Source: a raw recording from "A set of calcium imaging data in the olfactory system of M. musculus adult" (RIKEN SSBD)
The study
Two-photon GCaMP imaging in living adult mice of sensory neuron cell bodies, their axon terminals in olfactory bulb glomeruli, and mitral/tufted cell dendrites and cell bodies. The collection compares activity during nasal airflow (natural breathing, artificial sniffing or continuous flow) and during odors at several dilutions.

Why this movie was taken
It is one of a series of short scans of the dorsal bulb in an anesthetized mouse, showing mitral/tufted cell dendrites in glomeruli labelled with GCaMP3 (brighter when calcium rises). No odor is listed; sniff times and airflow condition are unknown. Both panels show the same 509 x 56 µm strip, 0.66 µm per pixel, enlarged 3x. Top: fluorescence in gray, fixed contrast, lightly smoothed. Bottom: dF/F against the mean of the whole movie, 5 µm blur: black no change, red +12%, yellow +32%, white +60% or more, blue -10%, cyan -20%. Because the reference is the movie mean, not a resting baseline, blue means below average. Detector offset is not subtracted, and motion and bleaching are not corrected. There are 120 frames, 0.061 s apart, 0.0 to 7.3 s.

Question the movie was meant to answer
Without a listed odor, does calcium in these dendrites change over the recording, and if so where and with what timing?

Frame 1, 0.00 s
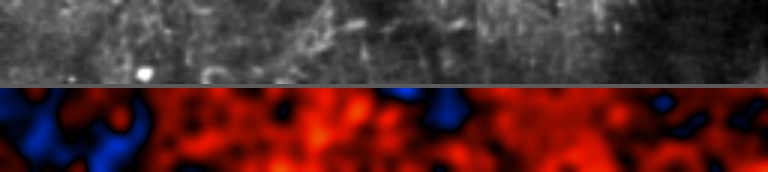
Mitral and tufted cells, the bulb's output neurons, each send an apical dendrite into a glomerulus, where its tuft meets axons of sensory neurons that share one odorant receptor. Those axons release glutamate, the tuft depolarizes, and calcium enters through glutamate receptors and voltage-gated channels. Periglomerular and short-axon cells restrain this drive. In other work, airflow alone drives sensory axons in about half of glomeruli [PMC13116878], so breathing alone can pace the bulb. GCaMP3 binds the calcium and brightens, but takes about 0.2 s to lose half its signal in cortical dendrites [PMC3465963], so it smooths rapid spiking. With no odor listed, the recording asks whether these dendrites still change activity, and whether neighbouring glomeruli do so together.

The dendrites form a fine, tangled neuropil here, with part of a small ring that is probably a tufted or periglomerular-layer cell body whose nucleus excludes GCaMP, and one very bright compact body that may be an overfilled cell. Calcium signal already averages about 6-8% above the movie mean in the central neuropil and past the centre, with spots up to 18%, but lies slightly below it at the near end and in patches around the bright body. The scan may have begun during an ongoing response; one frame cannot separate that from later bleaching or tissue movement.

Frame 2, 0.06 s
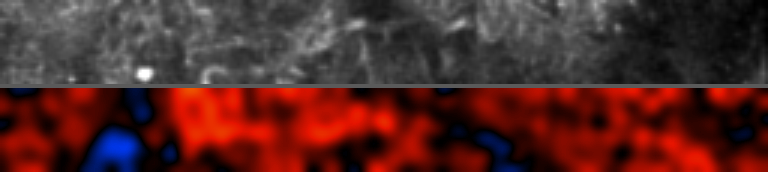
The dendrites across most of the strip hold their calcium signal above the movie mean, so the elevated state at the start was not a one-frame fluctuation. GCaMP3 decays too slowly to lose much signal in 61 ms, so a sustained elevation fits calcium left from earlier activity, though bleaching could also raise the first frames.

The neuropil beside the ring-shaped cell goes from an average of about 6% to 9% above the mean, while tufts past the centre ease from about 7% to 4%. Fresh glutamate input could begin in one place as it ends in another, but changes of about 3% in a single frame are too small to call a response.

The near-end neuropil that was at or slightly below average is now about 5% above it, while the patch beside the bright body stays low. This weakens my earlier suggestion that glomerular territories differ in state: much of that mosaic was probably noise.

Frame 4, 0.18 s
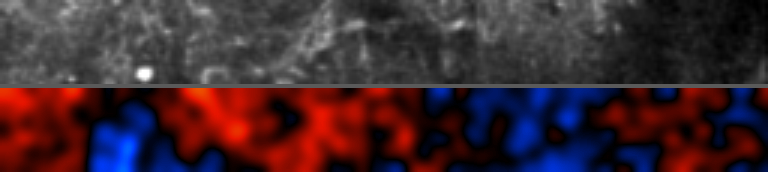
The mitral/tufted dendrites no longer share one state. Tufts around and beyond the ring-shaped cell still hold calcium signal averaging about 5-6% above the movie mean, and the near end holds a similar level. The neuropil past the centre stays about 3% above average at 0.12 s, then falls to about 3% below it by 0.18 s.

That drop, about 6% in one frame, is fast for GCaMP3. Calcium clearing after glutamate input ends could contribute, but a small shift in focus, or noise in this modest signal, is as likely. If it lasts, separate glomeruli declining at different times becomes plausible. Uniform bleaching fits poorly, because the central tufts did not dim alike.

The neuropil beside the bright body has now stayed below average in its lower part in every frame shown and its low zone has deepened to about 7% below, so my noise explanation was too broad: this patch differs consistently, perhaps because its activity comes later, or because tissue moves there.

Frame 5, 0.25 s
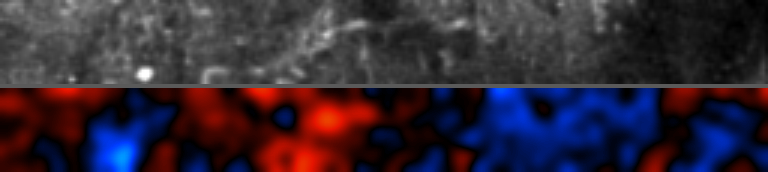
The mitral/tufted tufts are losing calcium signal over a wider area, as expected if earlier glutamate input has ended and calcium is being pumped out and buffered. Tufts past the centre stay about 4% below the movie mean for a second frame, in a broad, continuous zone, so the drop at 0.18 s was not single-frame noise. The near end and the neuropil by the ring-shaped cell, at about 7-10% above the mean at 0.12 s, fall to about 3%, while tufts just beyond that cell still average about 5%, with spots up to 17%.

This staggered decline is what I would expect if glomeruli carry separate inputs, each shaped by its own local inhibition, though territory borders are not visible here. Sideways movement is a poor rival, because the tissue stays in place to within about 0.3 µm; a small focus shift remains possible. The patch beside the bright body stays low, so it does not share this decline.

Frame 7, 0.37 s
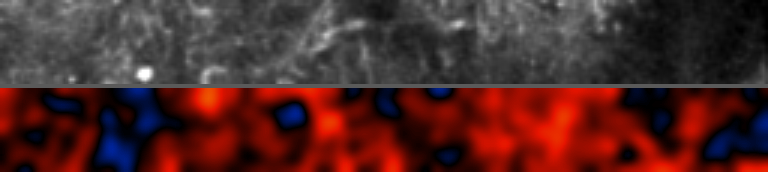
The mitral/tufted dendrites regain calcium signal across most of the strip, most strongly in the tufts past the centre. These go from about 4% below the movie mean, through a patchy state near it at 0.31 s, to about 8-9% above it, close to their level 0.37 s earlier. A new volley of sensory glutamate could do this, and airflow reaching many receptor types together would recruit neighbouring glomeruli almost at once. The neuropil by the ring-shaped cell joins, from about 1% to 6%.

A rise of some 12% in two frames is quick for GCaMP3, so brain movement with breathing or heartbeat remains a rival. Sideways sliding is too small to account for it, which leaves a shift in focus. Because regions that fell at different times now rise together, my staggered-decline reading of separate glomerular inputs is weakened.

The patch beside the bright body only returns close to average, so the rise is not uniform. Repetition at a breathing-like interval would suggest rhythm, but would not by itself rule out movement.

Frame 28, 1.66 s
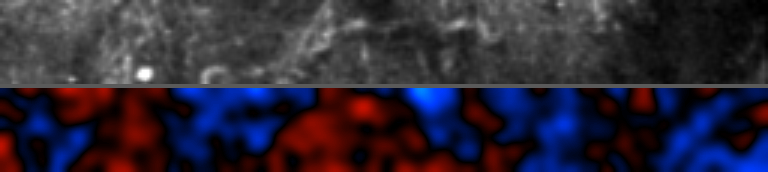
The mitral/tufted tufts past the centre repeat their calcium rise at a nearly fixed interval, as rhythmic sensory drive would make them do. Peaks at 0.74, 1.10 and 1.47 s follow the one at 0.37 s, each about 0.36 s apart (2.8 per second), with dips about 2% below the movie mean between them. Their height falls from about 8% to 4%, while the neuropil around the ring-shaped cell sinks from about 6% above to 3% below the mean. Fading drive or adaptation could cause this decline, and bleaching or focus drift could add to it. The rate fits breathing in anesthetized rodents, 2-4 Hz [PMC7378796], which could pace glutamate release or move the tissue in focus.

The patch beside the bright body follows another schedule. From about 1.2 s its dendrites rise, averaging 12% above the mean over a zone about 40 µm wide at 1.47 s, with spots near 18%, then ease to about 3%. This favours activity arriving later there, and bleaching cannot produce such a rise. The zone is plausibly part of one glomerulus.

Central tufts rise slightly at 1.66 s, but one frame does not establish a response.

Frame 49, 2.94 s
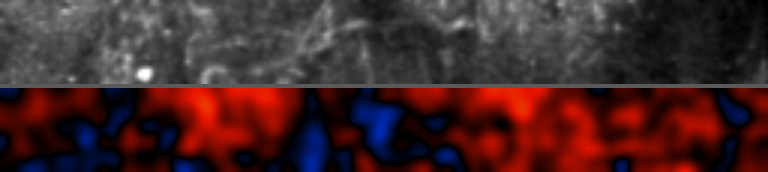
The mitral/tufted dendrites add slower, local calcium rises to a continuing rhythm. The patch beside the bright body rises a second time, averaging about 11-12% above the movie mean at 1.72-1.84 s with a spot near 30%, and returns to average by 2.02 s. Near-end tufts follow with about 7% at 1.84-1.90 s, then rise again to about 10% at 2.64 s, locally 20%, and ease to 3% by 2.82 s. Such rises last several frames and stay local, as separate glomerular inputs shaped by local inhibition would be.

Tufts past the centre keep peaking about every 0.36 s, at 1.78, 2.15, 2.52 and 2.94 s. The last reaches about 6-7%, after dips to 5-6% below the mean near 2.0 and 2.4 s, and spreads toward the far end. Neuropil around the ring-shaped cell rises with it, from 2% below at 2.82 s to 6% above at 2.94 s.

Recovery of these tufts argues against bleaching as the main cause of their decline. Focus movement with breathing remains a rival for the rhythm, less so for rises confined to one patch.

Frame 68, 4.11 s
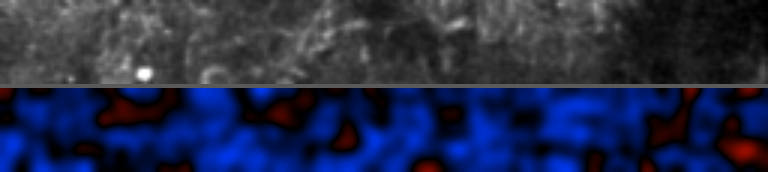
The mitral/tufted dendrites lose the calcium rise of 2.94 s within one cycle and continue to pulse around a falling average. Tufts past the centre are back at the movie mean by 3.07 s and 4% below it at 3.19 s, a loss within about 0.25 s that is quick for GCaMP3 but possible if part of the signal clears before the next input.

Peaks return at 3.31, 3.62 and 3.93 s, reaching only about 4%, 2% and 2% above the mean, while the dip at 3.80 s deepens to about 7% below it. The neuropil around the ring-shaped cell rises and falls at nearly the same times. The near-simultaneous fall between 4.05 and 4.11 s is therefore probably another downstroke of this rhythm. Weaker rhythmic glutamate input would lower the peaks in this way; a breathing-linked focus shift could mimic it.

Dendrites beside the bright body dip about 7% below average at 3.50 s and again at 3.86-3.99 s, the second time while tufts past the centre recover, so they do not simply follow their neighbours.

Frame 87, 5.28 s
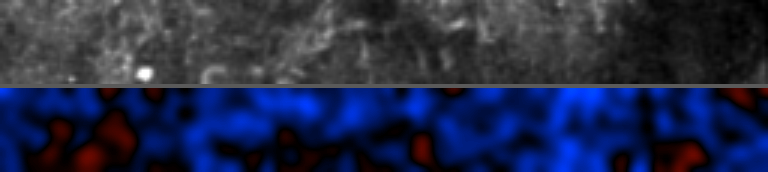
The mitral/tufted dendrites reach their lowest shared calcium level and then pulse below and around the movie mean. At 4.17-4.23 s the whole strip averages almost 5% below the mean, and no later rise in this interval matches the one at 2.94 s. A low state is expected if sensory drive weakens and calcium is pumped out, although bleaching could add to it.

The rhythm continues in tufts past the centre, with small peaks at 4.36, 4.72 and 5.03 s, reaching only 0-2% above the mean, and dips of about 4-5% below it at 4.54, 4.91 and 5.28 s. The brief brightening at 5.03 s is therefore one weak cycle rather than an isolated flicker. The neuropil by the ring-shaped cell shares these cycles and reaches about 3% above the mean at 4.36 s. Weak, paced glutamate volleys or breathing-linked focus movement could both do this.

Dendrites beside the bright body fall to about 10% below average at 4.60 s, then jump to about 4% above it between 4.66 and 4.72 s. That single-frame step is abrupt for calcium alone. By 5.21 s they are slightly above average, so the depression was temporary.

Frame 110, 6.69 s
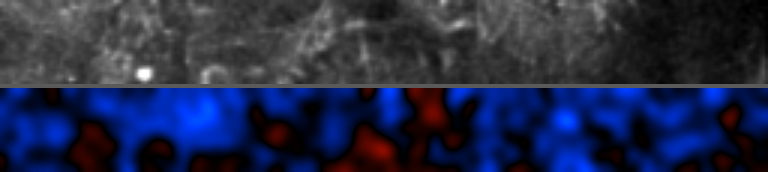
The dendrites beside the bright body produce the main calcium event of this interval. They rise from near average at 5.58 s to about 15% above it at 5.77 s, with spots near 25%, across a zone about 50 µm wide, and return to average by 6.01 s. Near-end tufts meanwhile sit about 5% below the mean, so the rise is local. A burst of glutamate input to one glomerulus fits its size and several-frame duration. Sideways sliding of the tissue, under 0.3 µm, is far too small to cause it; a local focus change is not excluded.

Tufts past the centre keep their pulse, with peaks at 5.46, 5.77, 6.13 and 6.44 s and dips about 3-5% below the mean between most of them. The strongest, at 6.44 s, averages about 5% with spots near 12%, and is gone by 6.56-6.63 s. Recurrence at the same 0.36 s interval makes noise a poor explanation for these brief rises.

Most of the strip is again about 3-4% below the mean at 6.69 s. That is a dip of the rhythm, so it need not mark the resting calcium level.

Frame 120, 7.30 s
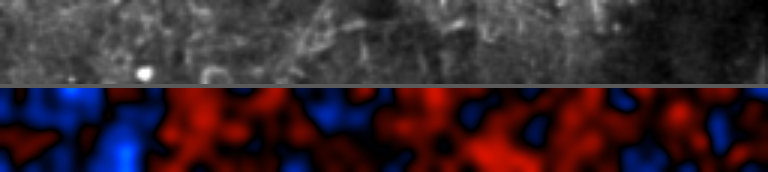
The mitral/tufted dendrites end with two stronger cycles of the same rhythm. Tufts past the centre reach about 6% above the movie mean at 6.87-6.93 s, fall to the mean at 7.05 s, and climb again to about 6% at 7.18-7.24 s, easing to 4% at the last frame. The neuropil around the ring-shaped cell rises to about 5% with each. The peaks are 0.37 s apart, within the 2-4 Hz breathing of anesthetized rodents [PMC7378796]. Mitral and tufted cells in that work follow breathing without odor, but breathing also moves the brain, and without sniff times these cannot be separated.

A focal spot about 27 µm wide, between the central process and those tufts, adds a larger rise. It reaches 35% at 6.93 s at the strip's border, fades to the mean by 7.12 s and brightens again, more weakly, at 7.24 s. A strongly driven tuft branch could do this, as could tissue shifting into focus there.

Dendrites beside the bright body stay about 5-7% below average from 6.99 s, so the rise is regional. Calcium signal changes without a listed odor, with a steady rhythm that is strongest past the centre.

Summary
Mitral and tufted cells receive glutamate from sensory axons in their glomerular tufts. Calcium entering the tufts brightens GCaMP3, while local interneurons limit the drive. The movie opened with the central tufts and those past the centre averaging about 6-8% above the movie mean, and this extra signal mostly faded within about a second. Three neighbouring scans also open bright, so part of this may be bleaching or a shared response at scan onset.

From start to end, tufts past the centre pulse: 21 peaks, 0.36 s apart (about 2.8 Hz), swinging roughly 7% from peak to dip on average. The neuropil around the ring-shaped cell shares the pulse; the central oblique process barely does. The rhythm rides on a slower change, lowest at 4.17-4.23 s, when the whole strip is almost 5% below the mean, and strong again at 6.87 and 7.24 s.

Dendrites beside the bright body keep a different schedule, with rises at 1.2-1.9 s (peak spot near 30% at 1.78 s) and 5.6-5.95 s (near 25%). Near-end tufts rise at 1.84-1.90 and 2.64 s.

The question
Yes for fluorescence; only partly for its cause. Without a listed odor, the signal changes in two ways. A regular 2.8 Hz rhythm is strongest past the centre and around the ring-shaped cell. Slower local rises appear beside the bright body, at the near end, and at the strip's border between the centre and the tufts past it at 6.87-6.99 s. The rate fits breathing in anesthetized rodents, 2-4 Hz, and mitral and tufted cells lock to breathing without odor in other work [PMC7378796]. Sideways movement stays below 0.3 µm and would change the signal by less than 2%, so it cannot explain either pattern. Neighbouring scans pulse at 2.7-2.9 Hz in bounded patches, one filling a bright glomerulus-like area, which favours neuronal activity. Focus movement with breathing is not excluded, and the rises and falls are near the speed limit of GCaMP3, whose signal halves in about 0.2 s in cortical dendrites [PMC3465963]. Without sniff times, the movie cannot show that airflow caused the rhythm.

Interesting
1. Neuropil around the ring-shaped cell peaks about 36 ms (26-47 ms) after tufts past the centre in each cycle. The far end lags too, so scan order along the strip is an unlikely cause. Different sensory latencies, or different shares of mitral and tufted dendrites, which lock to different breathing phases in other work [PMC7378796], could do this. Moderate confidence in the lag, low on cause. Test with faster imaging, tracked respiration, a calcium-insensitive red marker and naris closure.

2. Dendrites beside the bright body have two strong rises about 4 s apart, unrelated to the slow changes past the centre. This is slower than breathing and than the theta-frequency bursting known for external tufted cells, so it may reflect irregular network bursts or inhibition from other glomeruli. Two events cannot establish a period. Low confidence. Test with longer recordings and local block of GABA receptors.

3. The compact body stays very bright while the neighbouring ring-shaped cell keeps a dark centre. The bright cell may overexpress GCaMP3 or be unhealthy, but its display is partly saturated, so calcium changes inside it could be hidden. Moderate confidence that they differ in indicator filling, low on cause. Test with z-stacks, nuclear and cell-type markers, and odor responses.

